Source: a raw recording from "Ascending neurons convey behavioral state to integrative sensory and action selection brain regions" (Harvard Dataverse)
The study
A screen of ascending neurons, which project from the fly's ventral nerve cord to the brain. Axons were imaged by two-photon microscopy in cross-section in the neck (cervical) connective while tethered adult female Drosophila behaved on a spherical treadmill.

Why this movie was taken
It is the representative recording for one of 50 driver lines, each labelling different neurons; lines are not controls for each other. Here SS42740 split-Gal4 drives OpGCaMP6f (cyan, calcium) and tdTomato (red, activity-independent); whitish where both are bright. Top: side camera, fly facing right, scale unknown. Bottom: simultaneous two-photon section, about 0.18 µm/pixel horizontally, vertical scale unknown. White outlines and magenta numbers 0 and 1 are burned-in axon ROI marks that can hide axon signal; one ROI may contain several fibres. The 9.97 s excerpt (seconds 35-45 of a 150 s composite) runs at 30 frames/s, but the two-photon image updates only about 4.3 times/s. No CO2 puff is recorded. The panel is noisy, compressed and not dF/F, so small changes may be invisible; black margins are probably padding or motion correction. The window was picked automatically from fluorescence traces.

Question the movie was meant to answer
Does the fluorescence of these axons change with what the fly is doing, and if so, during which behaviours?

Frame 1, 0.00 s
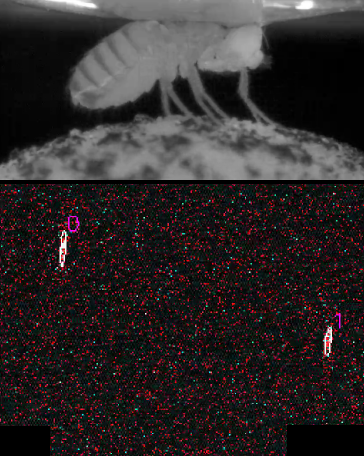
Ascending neurons have their cell bodies in the ventral nerve cord, the fly's counterpart of a spinal cord, and send axons through the neck connective to tell the brain what the legs and body are doing. Such reports could help the brain distinguish self-generated sensation from outside events, or choose the next action. Here SS42740 labels two axon sites, ROIs 0 and 1, far apart on opposite sides of the section, probably a left-right pair. When these axons fire, calcium enters through voltage-gated channels and OpGCaMP6f brightens, rising within a fraction of a second and decaying somewhat more slowly. tdTomato does not depend on calcium, so a change in both signals together would suggest axon movement rather than firing. The experiment asks which behaviours, if any, drive the calcium signal.

At this moment the fly appears to be supporting itself on the ball, with its visible front, middle and hind legs extended down to the surface and none raised to groom. One frame cannot separate standing from a phase of walking. Inside both ROIs tdTomato dominates and little OpGCaMP6f stands out from the noise, so the axons are probably near resting calcium, although the outlines cover much of each one.

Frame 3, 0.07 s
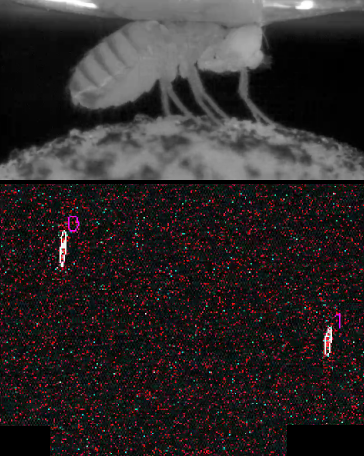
The fly is holding its posture: every visible leg keeps its place on the ball, and the ball's surface pattern does not shift beneath them. This favours quiet standing over a phase of walking, because in walking flies a leg swing typically takes only a few hundredths of a second and stance legs push the ball along, so 0.07 s of stepping should show some movement. A brief pause between steps is still possible. Standing is not necessarily silent for the nervous system, since leg motor neurons probably keep up a steady drive and load sensors probably report body weight against the ball.

Whether these ascending axons carry any of that cannot be updated yet: the two-photon section is still the same scan, down to its noise, so the unchanged OpGCaMP6f signal is not new evidence that the axons stayed quiet.

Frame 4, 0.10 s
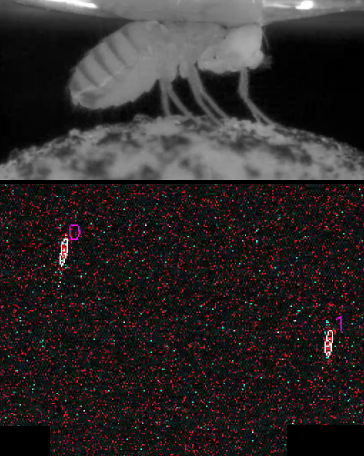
The axons have now been sampled a second time, and they still look close to rest while the fly stands. In this new scan tdTomato again dominates inside both ROIs, with only scattered OpGCaMP6f pixels no denser than the background speckle, so neither axon shows a calcium rise. The fly keeps every visible leg planted and the ball stays still, which pairs low OpGCaMP6f with quiet standing for two scans running. That fits neurons that are not strongly driven by steady posture or load, though weak tonic firing would be lost in this noise, and two scans cannot show what does drive them.

Both outlines have been redrawn slightly lower, and ROI 0 is shorter. With the fly motionless, this probably reflects a fresh segmentation of noisy tdTomato, perhaps with a small shift of the connective, rather than any change in the axons' activity.

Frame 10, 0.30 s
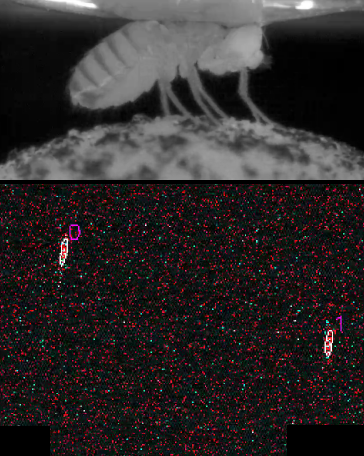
The fly is still standing: from the start of the clip to 0.30 s no visible leg lifts or swings, and the ball only creeps very slightly toward the abdomen, carrying the planted feet with it. A walking fly typically completes a full step in roughly 0.1-0.2 s, or about 0.06 s when fast (PMC3545443), so a gap between steps, left open earlier, is now unlikely. The fly has probably settled into a rest posture, with leg motor neurons holding steady muscle tension, letting the legs yield slightly, and the walking rhythm in the nerve cord not engaged. Small movements of the far-side legs could still be missed.

The ascending axons give no new reading, because this is still the scan first shown at 0.10 s, with the same speckle. The low OpGCaMP6f beside tdTomato therefore remains just two samples, and the quiet interval since then cannot be counted as further evidence that these neurons are silent during standing.

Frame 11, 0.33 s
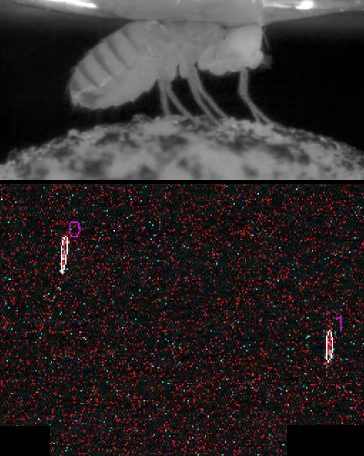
The axons have been sampled a third time, and they still appear near resting calcium while the fly stands with every visible leg planted on a motionless ball. In this new scan tdTomato fills most of what can be seen inside both ROIs, and the few OpGCaMP6f pixels in or beside ROI 0 are no more than the background speckle produces.

The new scan also says something about the unsampled gap before it. GCaMP6f signals in other fly neurons typically take a few tenths of a second to fade, so a strong burst since the last scan would probably have left some OpGCaMP6f glow. Sustained strong firing during this quiet stance is therefore less likely, though sparse spikes or a weak tonic signal could still be hidden.

ROI 0 is outlined longer again without a matching OpGCaMP6f rise, which supports noisy segmentation or slight tissue movement over a change in activity.

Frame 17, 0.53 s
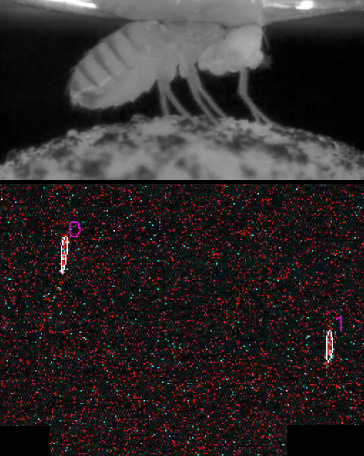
The fly keeps standing through 0.53 s, so its nerve cord is probably still holding posture with no walking or grooming rhythm. No visible leg lifts, swings or reaches toward the head or abdomen. The ball is not completely fixed: it creeps slowly toward the abdomen, and the planted feet ride back with it while the body, held by the tether, stays put. This is probably a slow postural yielding or a steady light push by the legs, not a step. Half a second without a swing makes this a sustained rest rather than a hesitation.

The ascending axons have not been sampled again: the section is still the scan first shown at 0.33 s, with identical speckle and outlines. Evidence for low OpGCaMP6f during standing therefore stays at three scans. With no stepping or other overt movement so far, the recording supplies only a resting baseline; whether these neurons report movement cannot be tested until the fly moves.

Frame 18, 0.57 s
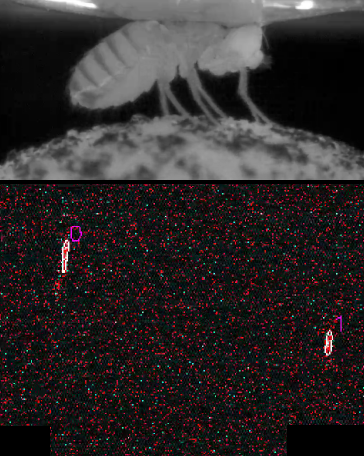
The axons have been sampled a fourth time, and both still look near resting calcium while the fly stands. tdTomato dominates what is visible inside ROIs 0 and 1, and OpGCaMP6f pixels there are no denser than in the surrounding speckle. The fly keeps its visible legs planted on a still ball, so low OpGCaMP6f has now accompanied standing in four scans spread over about half a second. That makes strong, sustained drive from posture or leg load less likely in these neurons, though a weak or constant tonic signal would not stand out.

Just ventral or dorsal to ROI 0 (the section's orientation is not given), a small tdTomato cluster lies beyond the shortened outline. It could be part of the same labelled axon missed by the segmentation, a neighbouring fibre, or chance noise. With no matching OpGCaMP6f rise, it gives no sign of firing.

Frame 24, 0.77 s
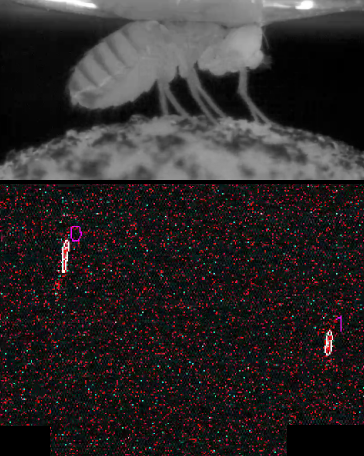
The fly stays at rest through 0.77 s: no visible leg lifts, and the head and abdomen hold their position. The ball continues its very slow creep toward the abdomen with the feet planted on it, so the leg motor system is probably supplying postural tension that yields gradually, without engaging a walking or grooming rhythm. The unmoving abdomen also gives no sign of bending or other large body movements that could drive ascending neurons independently of stepping.

The axons have not been sampled again, because the section is still the 0.57 s scan with the same speckle and outlines. Low OpGCaMP6f during standing therefore still rests on four scans, and the tdTomato cluster beyond ROI 0 has not been tested by a fresh image, so its persistence here does not make it more likely to be a real fibre.

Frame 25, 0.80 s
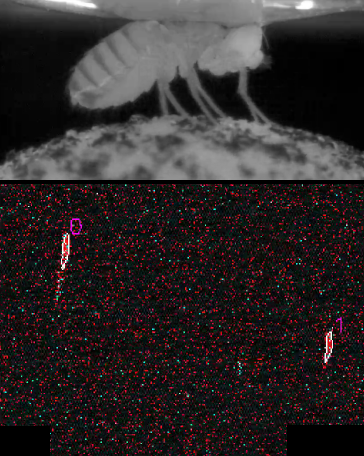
The two outlined axons still look near resting calcium in this fifth scan, while the fly keeps its visible legs planted on a nearly still ball. tdTomato fills most of ROIs 0 and 1, with only a few OpGCaMP6f pixels among it.

The tissue just beyond ROI 0 is more informative. Signal has returned where the earlier tdTomato cluster lay, now as a thin strand in line with the ROI, so chance noise is less likely and a real labelled process, either a continuation of this axon or a neighbouring fibre, is more likely. Its tdTomato is at least as strong as before, but OpGCaMP6f has now joined it, clearly above the surrounding speckle. That could mean a small calcium rise, or simply more of the process lying in this section, and one scan cannot establish firing. A tiny OpGCaMP6f cluster medial to ROI 1 is equally uncertain. Neither accompanies a visible limb movement, so if either is real activity, it arose during standing.

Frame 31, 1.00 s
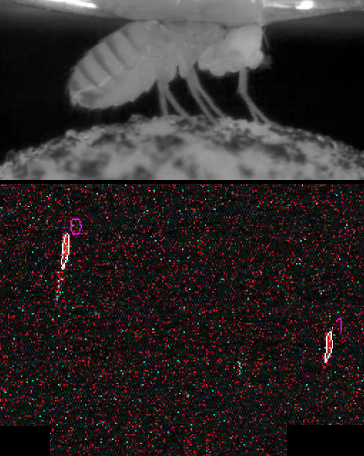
The fly keeps standing through 1.00 s: no visible leg lifts, and the abdomen and head do not shift. The planted feet and ball have together crept slightly toward the abdomen since the start, a drift now slowing. In other work on flies, low-force postural movements are controlled mainly by small, slow leg motor neurons, with large, fast ones used for high-force, ballistic movements (PMC7347388). A full second without a step or grooming reach fits that low-force state, although motor activity itself is not recorded here.

The ascending axons have no new reading, because the section is still the 0.80 s scan with identical speckle. The OpGCaMP6f-containing strand beyond ROI 0 and the tiny cluster medial to ROI 1 are therefore still single observations, and their persistence on screen says nothing about sustained calcium. What the interval does add is behavioral: no step or reach followed that scan within 0.2 s, so if either signal was real activity, it did not lead directly into an overt action.

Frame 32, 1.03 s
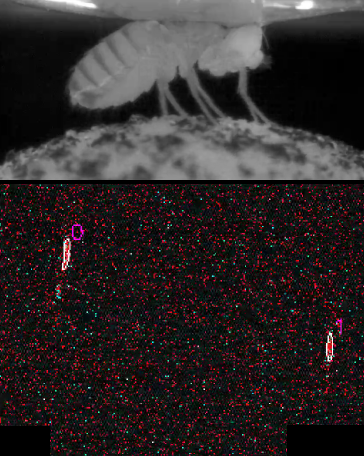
Both outlined axons still appear near resting calcium in this sixth scan: tdTomato dominates inside ROIs 0 and 1, while the fly keeps its visible legs planted on a nearly still ball. Standing has now continued for just over a second without a clear OpGCaMP6f rise in either axon.

The process beyond ROI 0 persists. A shorter cluster containing both OpGCaMP6f and tdTomato reappears in nearly the same place, so with signal there in three successive scans a real labelled fibre is now likely. Its OpGCaMP6f could reflect a small calcium rise that is fading, or simply resting fluorescence in a thin fibre whose balance of indicators differs from that of the outlined axon; without a stable baseline the two cannot be separated. The cluster medial to ROI 1 has gone. Noise, a weak, brief transient, or a thin fibre slipping out of the section could each explain that.

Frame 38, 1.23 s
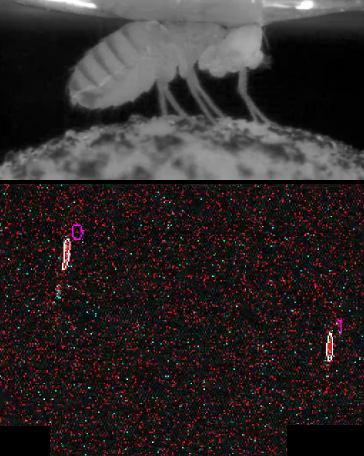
The fly does not visibly step through 1.23 s: its legs stay planted, the head and abdomen hold position, and the slow creep of ball and feet toward the abdomen has almost stopped. The nerve cord is therefore probably still in the same resting state, with posture maintained and no stepping or grooming program engaged.

The ascending axons were not sampled again, because the section is still the 1.03 s scan with identical speckle. Low OpGCaMP6f in ROIs 0 and 1 during standing still rests on six scans, and the process beyond ROI 0 has no new test of whether its OpGCaMP6f is fading or is simply resting fluorescence. Continued stillness gives no sign that any weak signal in that process accompanied preparation for an imminent movement, although such a signal need not lead to action at all.

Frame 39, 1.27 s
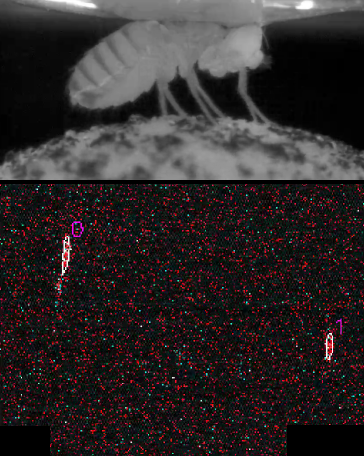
Both outlined axons still appear near resting calcium in this seventh scan, with tdTomato dominating inside ROIs 0 and 1 while the fly stands, its visible legs planted on a still ball.

The process beyond ROI 0 has not faded. It appears for a fourth successive scan, again containing OpGCaMP6f and now drawn out into a thin strand that begins almost at the end of the lengthened outline. A single small calcium transient caught at 0.80 s should have kept declining by now, so steady resting fluorescence, or possibly weak ongoing firing, fits better; the changing length is probably noise or slight tissue movement. Its near-contact with ROI 0 suggests one continuous axon, but its higher proportion of OpGCaMP6f favours a neighbouring fibre with a different indicator balance. Neither is settled.

A loose scatter of OpGCaMP6f pixels near the middle of the connective is a single observation and could be chance noise.

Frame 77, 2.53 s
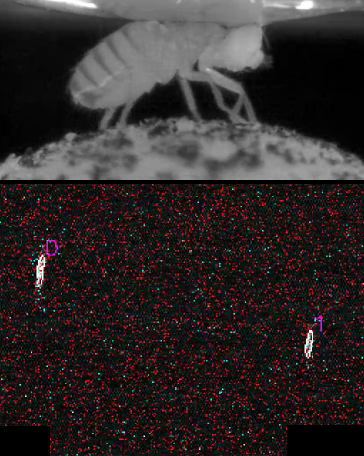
The fly ends its rest, and the ascending axons brighten with the first movement. At 1.86 s a front leg swings out ahead of the head, and within 0.1 s other legs follow and the ball turns. From 1.93 s its near face moves toward the head, with marks nearer its top moving less. Straight backward walking would move both about equally, so this is mainly a turn toward the fly's near side, about 30 degrees by 2.53 s.

Both axons were still at baseline at 1.73 s. In the scan shown from 1.96 s OpGCaMP6f is already higher in ROI 1, and ROI 0 climbs over this and the next two scans; by 2.43 s the signal inside both outlines is roughly half again its resting level. tdTomato stays nearly constant, so calcium entry, rather than movement through the section, best explains the rise. Firing began close to movement onset, though slow scanning cannot show which came first. Both axons shift, probably because movement displaces the connective. At 1.50 s a small OpGCaMP6f cluster reappears medial to ROI 1 where one lay at 0.80 s, making a thin labelled fibre there more likely.

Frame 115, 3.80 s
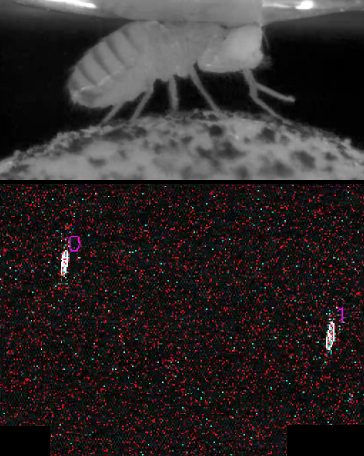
The fly moves in bouts, and its ascending axons stay bright throughout. After a brief pause ending near 2.7 s, the ball's near face runs fast toward the abdomen until about 3.1 s, a turn away from the near side of roughly 45 degrees with some forward progress; a hind leg trails in the air behind the abdomen at 2.96 s as its stance ends. From 3.1 to 3.5 s the ball rolls more like straight forward walking. It then nearly stops and turns only a little, while a front leg is lifted ahead of the head repeatedly, about every 0.1 s, and the middle legs hold. That is a normal stepping tempo, so these are probably front-leg swings or searching taps; nothing shows a leg grooming the head.

OpGCaMP6f in both axons remains well above the standing level in every scan, whether turning, going forward or almost stopped, and tdTomato does not rise with it. ROI 1 is brightest at 2.66 s. Both axons shift together, so the connective is displaced, but this does not account for a change in one indicator alone. At 2.66 s, and faintly at 3.36 s, a tdTomato-rich strand appears medial to ROI 0, probably a fibre carried into the section.

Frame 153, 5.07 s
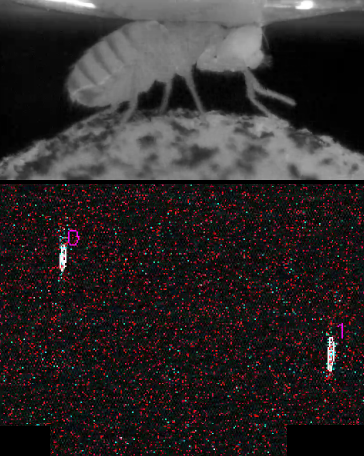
The fly turns, pauses and turns back, while its ascending axons stay at a raised calcium level through all three phases. The ball's near face runs toward the abdomen until about 4.05 s, a turn away from the near side, with a front leg still raised at 3.96 and 4.02-4.06 s. From 4.1 to 4.5 s the front legs are drawn together and move as a pair with their tips near the ball, which drifts and rocks slowly. They may be sharing load at a foothold; brief front-leg rubbing is possible. From 4.55 s the ball turns the other way, and the fly swings back toward its near side by nearly 70 degrees while also progressing forward, with front legs lifting ahead in rapid swings.

OpGCaMP6f in both axons stays well above its standing level, even while the ball moves little, so calcium outlasts brief gaps in stepping or reflects the continued leg activity. Both axons shift most in the 4.06 s scan, but ROI 0 is equally bright or brighter at 4.75 s when nearly back in its resting place, which argues against displacement as the source. The strand medial to ROI 0 returns at 4.52 s, again probably a fibre entering the section.

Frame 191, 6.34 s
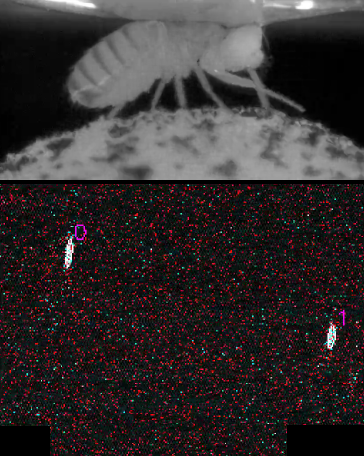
The fly now moves almost continuously, chiefly turning, and its ascending axons stay bright without a peak tied to a particular step. From 5.05 to 5.4 s the ball's near face races toward the abdomen, a turn of about 50 degrees away from the near side. Slower movement follows, with the front legs close together on the ball at 5.5 s, then a second turn the same way from about 5.7 to 6.2 s. After 6.2 s the ball reverses and the fly turns toward its near side. Front legs lift ahead at 5.7 s and again from 6.0 s, are down at 5.8-5.9 s, and reach far forward at 6.32 s. They rise and fall at stepping tempo during both turn directions, so they are probably ordinary swings.

OpGCaMP6f fills most of both outlines and fringes them, with tdTomato close to its standing level, so movement-related calcium is likely on both sides. ROI 0 dips briefly at 5.22 s while ROI 1 stays high, which could be independent variation or sampling of a deformed section. Both axons shift far together at 5.45 s and return by 5.68 s, probably as body movements pull the connective.

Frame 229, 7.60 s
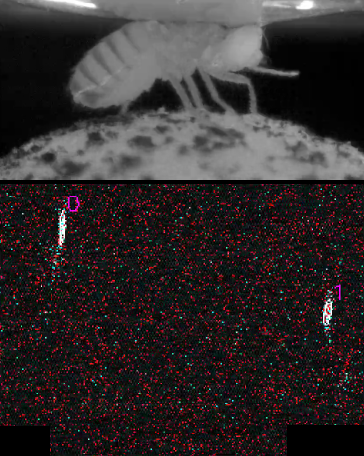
The fly switches turn direction several times, and its ascending axons are about as bright as at any time so far. The ball's near face moves toward the head until about 6.6 s, briefly back, then fast toward the head again at 6.75-7.0 s, so the fly mostly turns toward its near side; a component of backward walking is likely at 6.6-7.0 s, when the ball also pitches toward the head. From 7.0 to 7.6 s it alternates in short, smaller turns. Front legs lift ahead repeatedly, at stepping tempo.

OpGCaMP6f is strong in both axons from 6.38 to 7.08 s, extending past both ends of ROI 0 at 6.62 s, while tdTomato changes little. Vigorous turning, the backward component or simply prolonged activity could underlie the high level. At 7.55 s OpGCaMP6f again marks the strand beyond ROI 0, which also contains tdTomato. Both axons shift back and forth, so the connective is still being tugged. The strand medial to ROI 0 returns at 7.31 s with both indicators, consistent with a fibre moving briefly into the section.

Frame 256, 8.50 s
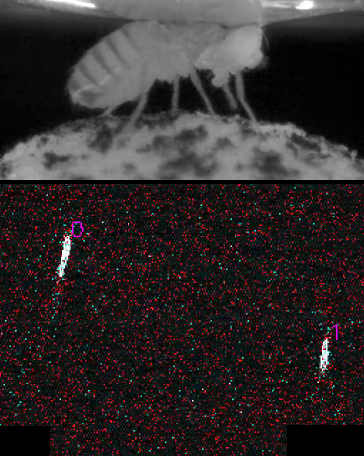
The fly makes a long turn toward its near side, about 90 degrees between 7.6 and 8.5 s. The ball's near face moves toward the head almost throughout, but its marks nearer the top move less and the ball does not pitch, which fits turning in place rather than walking straight backward; the near-side legs would then be stepping backward as the far-side legs step forward. A hind leg reaches behind the abdomen at 8.2-8.3 s and front legs lift ahead repeatedly. From about 8.3 s a rounded lobe grows beneath the head, separate from both front legs. This is the proboscis beginning to extend, so a feeding or cleaning motor program may be joining locomotion.

OpGCaMP6f remains high in both axons through the turn, with tdTomato little changed; ROI 0 is outlined longest and nearly filled at 8.48 s. No extra rise marks the start of the extension. OpGCaMP6f also trails beyond ROI 1 in the 8.24 s scan and beyond ROI 0 at 8.48 s. The strand medial to ROI 0 reappears at 8.24 s as ROI 0 shifts laterally, further supporting a fibre carried into the section.

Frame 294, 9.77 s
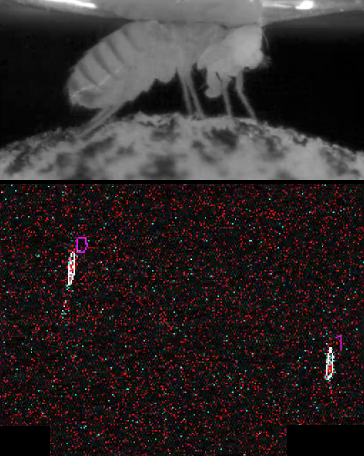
The fly extends its proboscis fully while its turning breaks into bouts, and its ascending axons begin to dim. The long turn toward the near side ends near 8.68 s and reverses gently until 8.9 s. The fly then stands almost still until about 9.2 s with its proboscis hanging well out, and turns about 50 degrees away from the near side by 9.6 s before slowing again. The proboscis is longest near 9.2 s, with its rounded tip and a pair of small projections, probably the palps, visible; by 9.54 s it is shorter but still out. Planted hind feet sweep back as the ball turns.

OpGCaMP6f drops in ROI 1 at 8.71 s, stays intermediate in both axons during the extension and the next turn, and falls further by 9.64 s, when more tdTomato-only area shows inside both outlines. tdTomato itself holds, so calcium is probably declining. Thus full extension brings no added signal here. The turn at 9.2-9.6 s brings at most a small recovery. Both axons are displaced and ROI 0 tilts in the 9.18 s scan, so the connective is also deformed.

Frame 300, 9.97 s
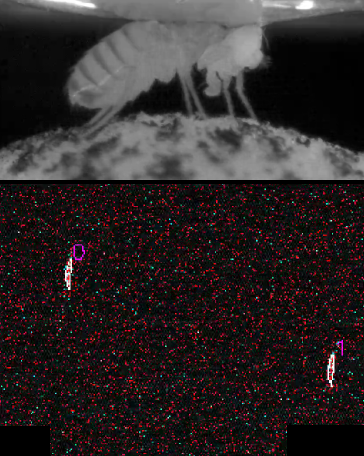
The fly has almost stopped: every visible leg is down, and the ball creeps a little further toward the head until about 9.87 s, carrying the planted feet, most clearly the hind ones, before it too comes to rest. No leg visibly swings, so this is probably the end of a small postural adjustment. The proboscis is still partly extended, so the fly has not returned to its first resting state.

A new axon scan, first shown at 9.87 s, has tdTomato-only area again filling more of both outlines and less OpGCaMP6f than during movement, though not yet as little as during the first rest. tdTomato has not fallen with it, and both axons are still displaced, so a calcium decline fits better than the axons leaving the section. The strand beyond ROI 0 has largely vanished and may have left the plane. With a rise at movement onset, a raised level through turning and stepping, and a fall as movement ends, the excerpt supports neurons that are more active when the fly moves; repeated bouts would be needed to assign a specific behaviour.

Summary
Ascending neurons carry information from the ventral nerve cord through the neck connective to the brain, potentially telling it what the body is doing. SS42740 labels two axon sites, probably a left-right pair, whose firing should raise OpGCaMP6f relative to tdTomato.

From 0 to 1.83 s the fly stood with its legs planted while the ball crept very slightly; tdTomato dominated both axons. At 1.86 s a front leg swung out and the ball began to turn. OpGCaMP6f was already higher in ROI 1 in the scan shown from 1.96 s and had risen in both axons by 2.43 s, to roughly half again the resting signal, with tdTomato unchanged. It stayed high while the fly moved in bouts. Most ball motion was turning, alternately toward and away from the near side, including a long near-side turn at 7.65-8.68 s. Forward walking was clearest at 3.1-3.5 s, and a backward component likely at 6.6-7.0 s. The proboscis extended from about 8.3 s and was longest near 9.2 s. OpGCaMP6f fell from 8.7 s and further by 9.64-9.87 s as the fly stopped. No peak matched an individual step.

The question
Yes, within one excerpt: the fluorescence of these axons changes with behaviour. OpGCaMP6f was low in all nine standing scans, clearly higher in both axons during movement, and fell as movement ended. tdTomato stayed nearly constant, and axons near their resting position during movement were just as bright, so displacement alone does not explain the rise. Turning and walking are the associated behaviours. The rise did not depend clearly on turn direction, and neither axon clearly preferred one direction. Proboscis extension added no visible signal. There is one long active period, so selectivity for turning, walking or leg movement in general is unresolved, and grooming was not clearly seen. Slow scanning cannot show whether firing preceded movement, and the panel is not dF/F.

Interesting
1. Extra labelled strands recur: one beyond ROI 0 (clearest 0.80-1.50 s) with a higher OpGCaMP6f share than the outlined axon, and one medial to ROI 0 (2.66, 3.36, 4.52, 7.31 and 8.24 s), usually when ROI 0 shifts sideways. Real fibres are likely; their identity and activity are uncertain. Single-neuron labelling and separate ROIs could resolve this.

2. Both axon sites shift together during movement, by up to about 4 µm sideways, and end displaced while the fly nearly stands with its hind legs extended back. The nerve cord is known to move and deform during behaviour (PMC6197219), and posture may load the connective. Shared displacement is fairly certain; its cause is not, since drift could contribute. Tracking tdTomato against leg angles, with volumetric imaging, could test it.

3. The proboscis extends as turning ends, and the axons dim over the same period. The extension is clear; whether it is linked to the dimming, or simply coincides with less movement, is not. Comparing extensions during rest and walking could separate the two.

